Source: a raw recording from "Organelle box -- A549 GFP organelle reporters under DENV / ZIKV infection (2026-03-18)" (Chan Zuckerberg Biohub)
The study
Live A549 human lung adenocarcinoma cells, each well carrying one GFP-tagged organelle marker, were imaged in 3D every 6 hours on a spinning-disk confocal in four conditions: two uninfected replicate wells, Dengue virus and Zika virus. The archive gives no dose and says only that filming began a few hours after virus was added to the infected wells.

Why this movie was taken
It is one of 18 uninfected control fields for the MAP4 marker, from well B1, for comparison with infected fields; it was not chosen for what it shows. Left: GFP-tagged MAP4, a marker for microtubules, as a maximum projection that may not span the whole cell depth, shown with gamma 0.7; the brightest parts can saturate. Right: label-free phase, one plane, same field. There are 4 frames, at 0, 6, 12 and 18 h after the first; 0.353 µm per pixel. Cells can move, divide or detach unseen between frames. No nuclear or membrane channel is shown, and bleaching, drift and focus are uncorrected. Fields of one well may overlap and are not independent replicates.

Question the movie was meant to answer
Without virus, what do the microtubule marker, cell shape and cell number look like over 18 h, and what, if anything, changes?

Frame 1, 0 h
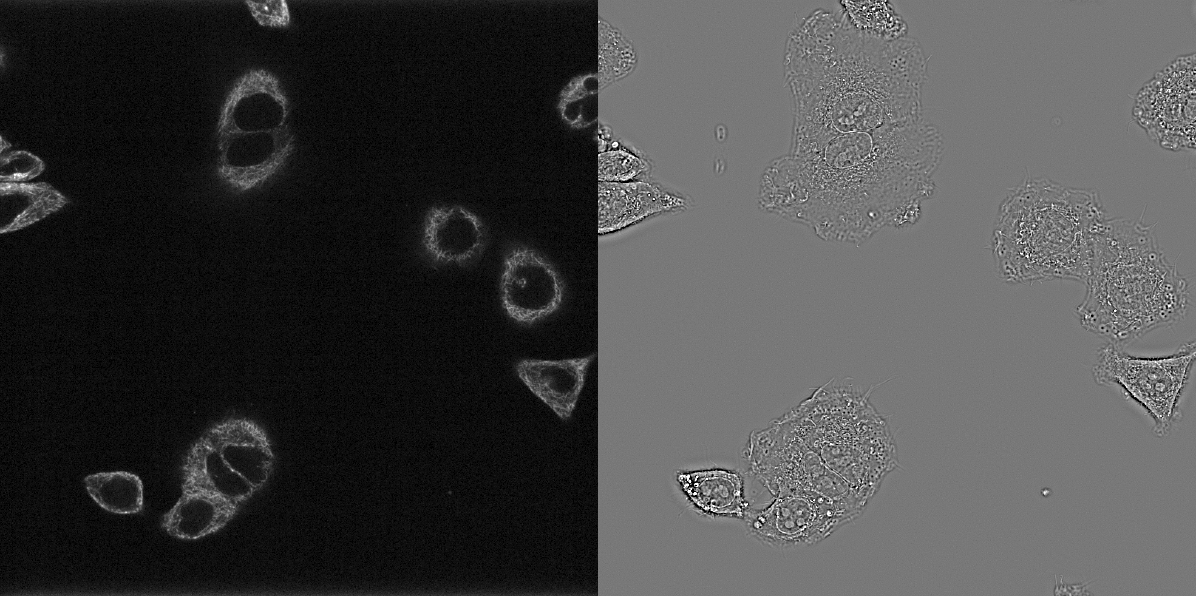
These uninfected A549 cells, a lung adenocarcinoma epithelial line, are in interphase, with their microtubules arranged as cages around the nuclei. MAP4 binds along microtubules and stabilises them, so its GFP tag reports the polymer lattice that positions organelles, carries vesicles and supports cell shape. At mitosis this lattice is normally dismantled and rebuilt as a spindle. Flaviviruses are known to reorganise perinuclear membranes and microtubules (for Zika virus, PMC8699624), so this field tests how much the array, cell shape and cell number vary without virus.

About fifteen cells, several cut by the field edge, grow sparsely as singles and small islands. MAP4 forms a fine filamentous mesh that surrounds nuclei and leaves nearly all of them dark, and I see no spindle or rounded mitotic cell. One exception is the right-hand cell of the mid-right pair, which has a small ring-shaped MAP4 focus lying over its nucleus; microtubules entering a pit in the nuclear surface would look like this, as would a centrosome resting there. Phase shows that the flattest cells spread well beyond their MAP4 signal; their thin margins probably hold microtubules outside the projected depth or too dim to show, so the rings need not mark the array's true limits. Compact, tapered cells fill more completely with MAP4, probably because they are thicker. In the upper pair and lower island, nuclei lie side by side with only a thin MAP4-bearing strip between them, which suggests closely apposed neighbours, possibly sisters, though binucleate cells cannot be excluded without a membrane marker.

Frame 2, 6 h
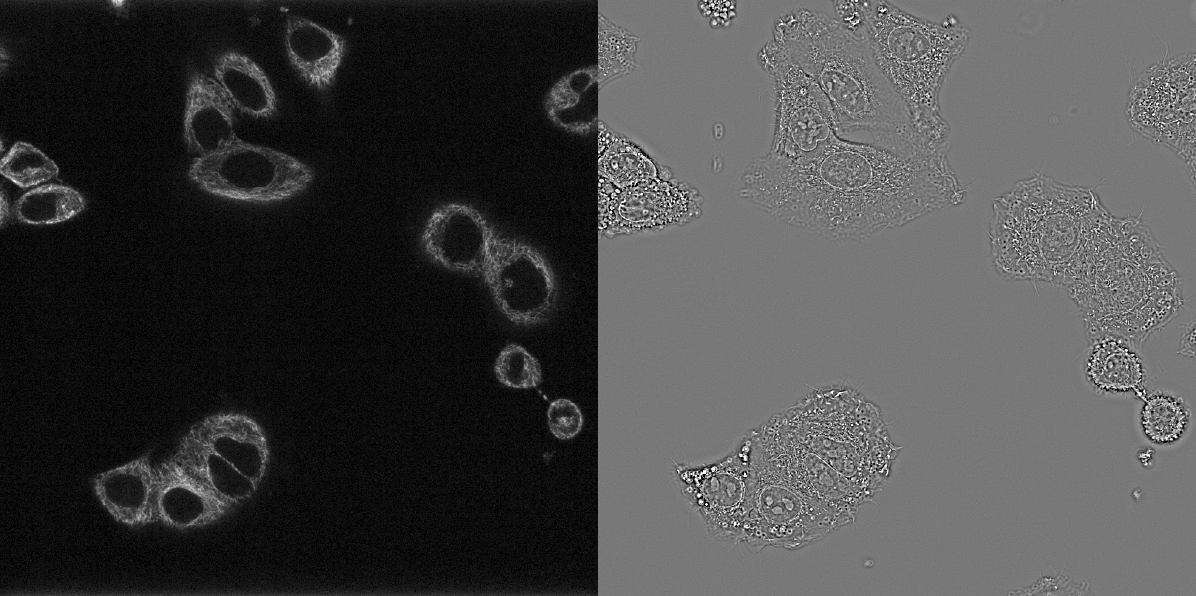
One of these uninfected cells is finishing division. Where the triangular interphase cell sat, two small round cells are joined by a thin, interrupted MAP4-positive bridge, as expected for microtubules bundled on either side of a midbody. They are very probably its daughters, though mitosis itself fell between frames. Both already have a MAP4 mesh at the periphery; the upper daughter's surrounds a dark nuclear region, while the lower daughter also has a dense MAP4 mass at its centre. Interphase arrays are therefore probably re-forming, unevenly, before the daughters respread or complete abscission.

The upper pair has become a cluster of three MAP4 cages, with a fourth cell alongside that is most simply the top-edge cell moved in. Division of one pair member best explains the third cage: the pair's nuclei outlined about 160 and 180 µm², whereas two of the three now outline only about 115 to 135 µm² and the third, in a large lens-shaped cell, about 190 µm². Entry of another cell remains possible. The lens-shaped cell has a clear phase boundary, favouring separate neighbours over a binucleate cell if it belongs to the original pair. The tapered cell, which met the lower island only at one corner, has flattened and now abuts it along a broad side. The adjacent nuclei there remain separated by their thin MAP4 strip. Shape, contacts and number therefore change without virus, while most cells keep perinuclear lattices.

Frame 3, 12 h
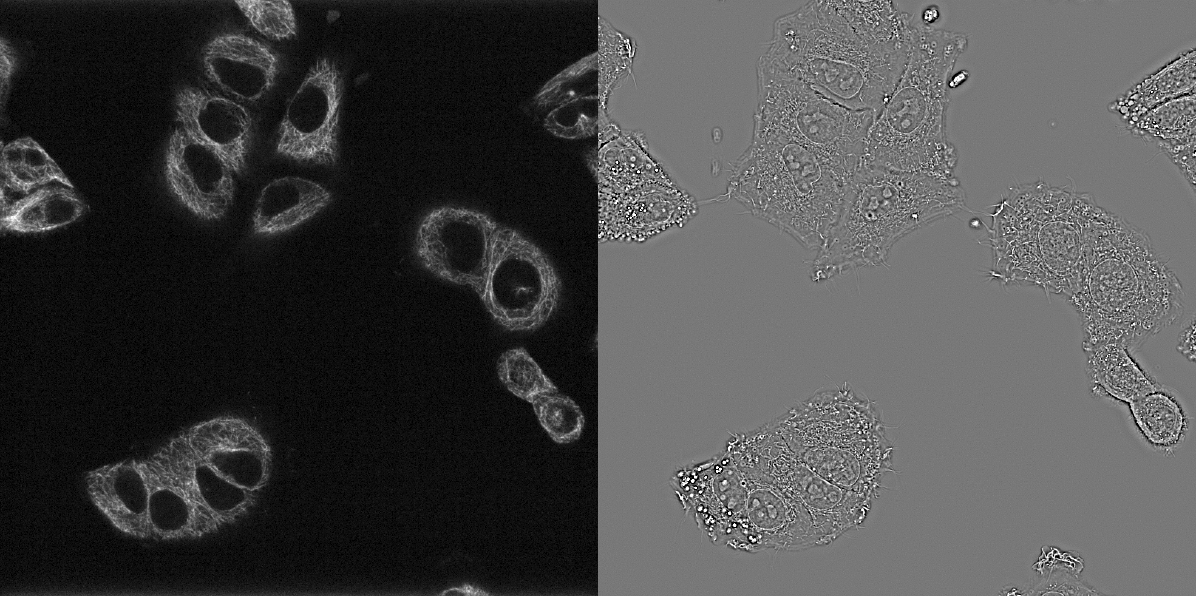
The upper island has gained a MAP4-caged cell, most simply because one member divided between frames. The large lens-shaped cell is the best candidate: two smaller cells now occupy its area, one tapered and one closely apposed to a neighbour, and its nucleus, the largest in the island at about 190 µm², has been replaced by outlines no larger than about 155 µm². I see no spindle or midbody, so rearrangement or entry could also explain the gain, particularly as another cell is entering from the top edge. All five island members have interphase arrays, so any mitosis has been followed by microtubule regrowth. In phase, fine threads 12 to 15 µm long, without visible MAP4, now link this island to a left-edge cell and to the mid-right pair.

The daughters at the lower right have drawn together and their stretched bridge is no longer evident, though abscission cannot be confirmed. Their MAP4 meshes are fuller; the upper daughter has flattened while the lower remains rounded, with MAP4 still massed at its centre, so the two are respreading at different rates.

The right-hand cell of the mid-right pair keeps the MAP4 focus over its nucleus that it had at 0 and 6 h, now drawn out and branched. Prophase is too brief to explain its persistence; microtubules in a nuclear fold are likelier.

The lower island keeps its four nuclei, but its arrays pack into a more continuous sheet. Its leftmost cells have more refractile granules, possibly lipid droplets or vacuoles, which shows that such granularity can arise without virus.

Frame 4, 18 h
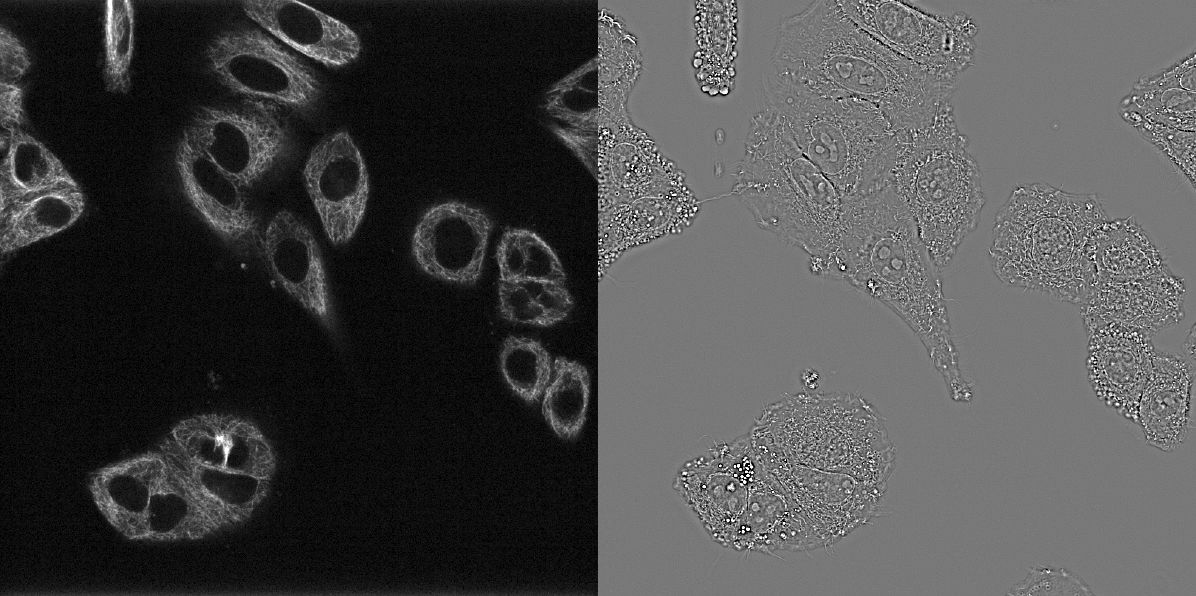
At least one more uninfected cell has probably divided. The right-hand member of the mid-right pair has been replaced by two smaller cells meeting along a flat border, most likely daughters, with MAP4 strands crossing their dark central regions, so their nuclei are probably lobed or folded. The small focus that lay over the mother's nucleus from 0 to 12 h is no longer recognisable as a single structure.

The upper cell of the paired nuclei in the lower island is probably entering mitosis. Two very bright MAP4 foci a few micrometres apart, with a tapering strand below them, now lie over its nucleus, where there was no focus at 12 h. Its surrounding mesh has dimmed by roughly a fifth while its neighbour's has not, and its nuclear outline is no longer clear in phase. MAP4 is still excluded from the nuclear region on either side and the cell has not rounded, so the envelope is probably intact. This fits prophase asters: in other human cells, centrosomal microtubules grow and the peripheral array thins during about the last 16 min before the envelope opens (PMC5778756). Microtubules bundled in a nuclear fold remain possible.

The earlier daughters have respread, with full MAP4 cages around clear nuclei.

In the upper island, the lowest cell has extended a long process into open space. MAP4 fades along it, so microtubules probably support its proximal part at least. The cell at the top edge has moved in and a second, elongated cell is entering beside it, so migration also raises cell number. Most arrays remain interphase-like, with no field-wide collapse over 18 h.

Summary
MAP4 binds and stabilises microtubules, so its GFP tag shows the lattice that supports cell shape and transport around each A549 nucleus. At 0 h about fifteen cells grow sparsely, nearly all with interphase cages. By 6 h the triangular cell has been replaced by two round cells joined by a MAP4-positive bridge, very probably late cytokinesis. These daughters rebuild their arrays by 12 h, unevenly, and are spread by 18 h. The upper island gains cells by 6 and 12 h, most simply through one division in each interval plus entry from the edge, and one of its members extends a long process at 18 h. The right-hand cell of the mid-right pair becomes two smaller cells between 12 and 18 h, most likely by division. In the lower island, the tapered cell makes broad contact by 6 h and the arrays pack together. At 18 h a cell there probably enters mitosis, with paired bright foci over its nucleus and a thinner surrounding mesh. No complete mitosis is captured, so full microtubule disassembly and spindle formation are inferred from known biology.

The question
The movie answers partly. Without virus, the microtubules stay as filamentous perinuclear cages in most cells in all four frames, with no field-wide collapse. Cells change shape, make contacts and round up at division (6 h), then respread (12 and 18 h). Visible cells rise from about fifteen to roughly the mid-twenties, through division and migration across the field edge, so the rise is not a growth rate; the area covered by cells in phase rises from about 29 to 45%. The MAP4 array also spreads, from about a third to a half of that covered area. The same increases occur in three other uninfected fields examined, one of this well and two of the other, so they are ordinary for these controls, although focus, cell thickness or expression could cause the fuller mesh. Six-hour gaps and no nuclear or membrane marker prevent exact counts, and nothing in this field measures a viral effect.

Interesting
1. The mid-right cell carries a MAP4 focus over its nucleus at 0, 6 and 12 h, before its probable division. That is too long for prophase. Microtubules in a nuclear fold, or a centrosome resting over the nucleus, fit better (moderate confidence). The new, much brighter paired focus at 18 h in the lower island is more likely mitotic: its cell's mesh is thinning, and in another uninfected field of this well a cell with a similar bright branched focus gave way to two cells by the next frame (moderate confidence). Lamin and pericentrin labels with frequent z-stacks would distinguish these.

2. One daughter is still rounded at 12 h, at least six hours after division began, with MAP4 massed at its centre in both frames. In an uninfected field of the other well, a pair still in cytokinesis at 0 h had flattened, with open cages, by 6 h. This suggests slow respreading here, through weak adhesion, delayed abscission or light stress (low to moderate confidence, one pair). Imaging every few minutes at different light doses, with a midbody marker, would test it.

3. In phase, a thread about 15 µm long links a left-edge cell to the upper island at 12 and 18 h, without visible MAP4; a similar one between that island and the mid-right pair is present only at 12 h. They could be retraction fibres or tunnelling nanotubes. A549 nanotubes contain actin throughout and tubulin only in their thicker parts (PMC10427768), so missing MAP4 does not decide. Actin and membrane labels, with cargo tracking, would tell.

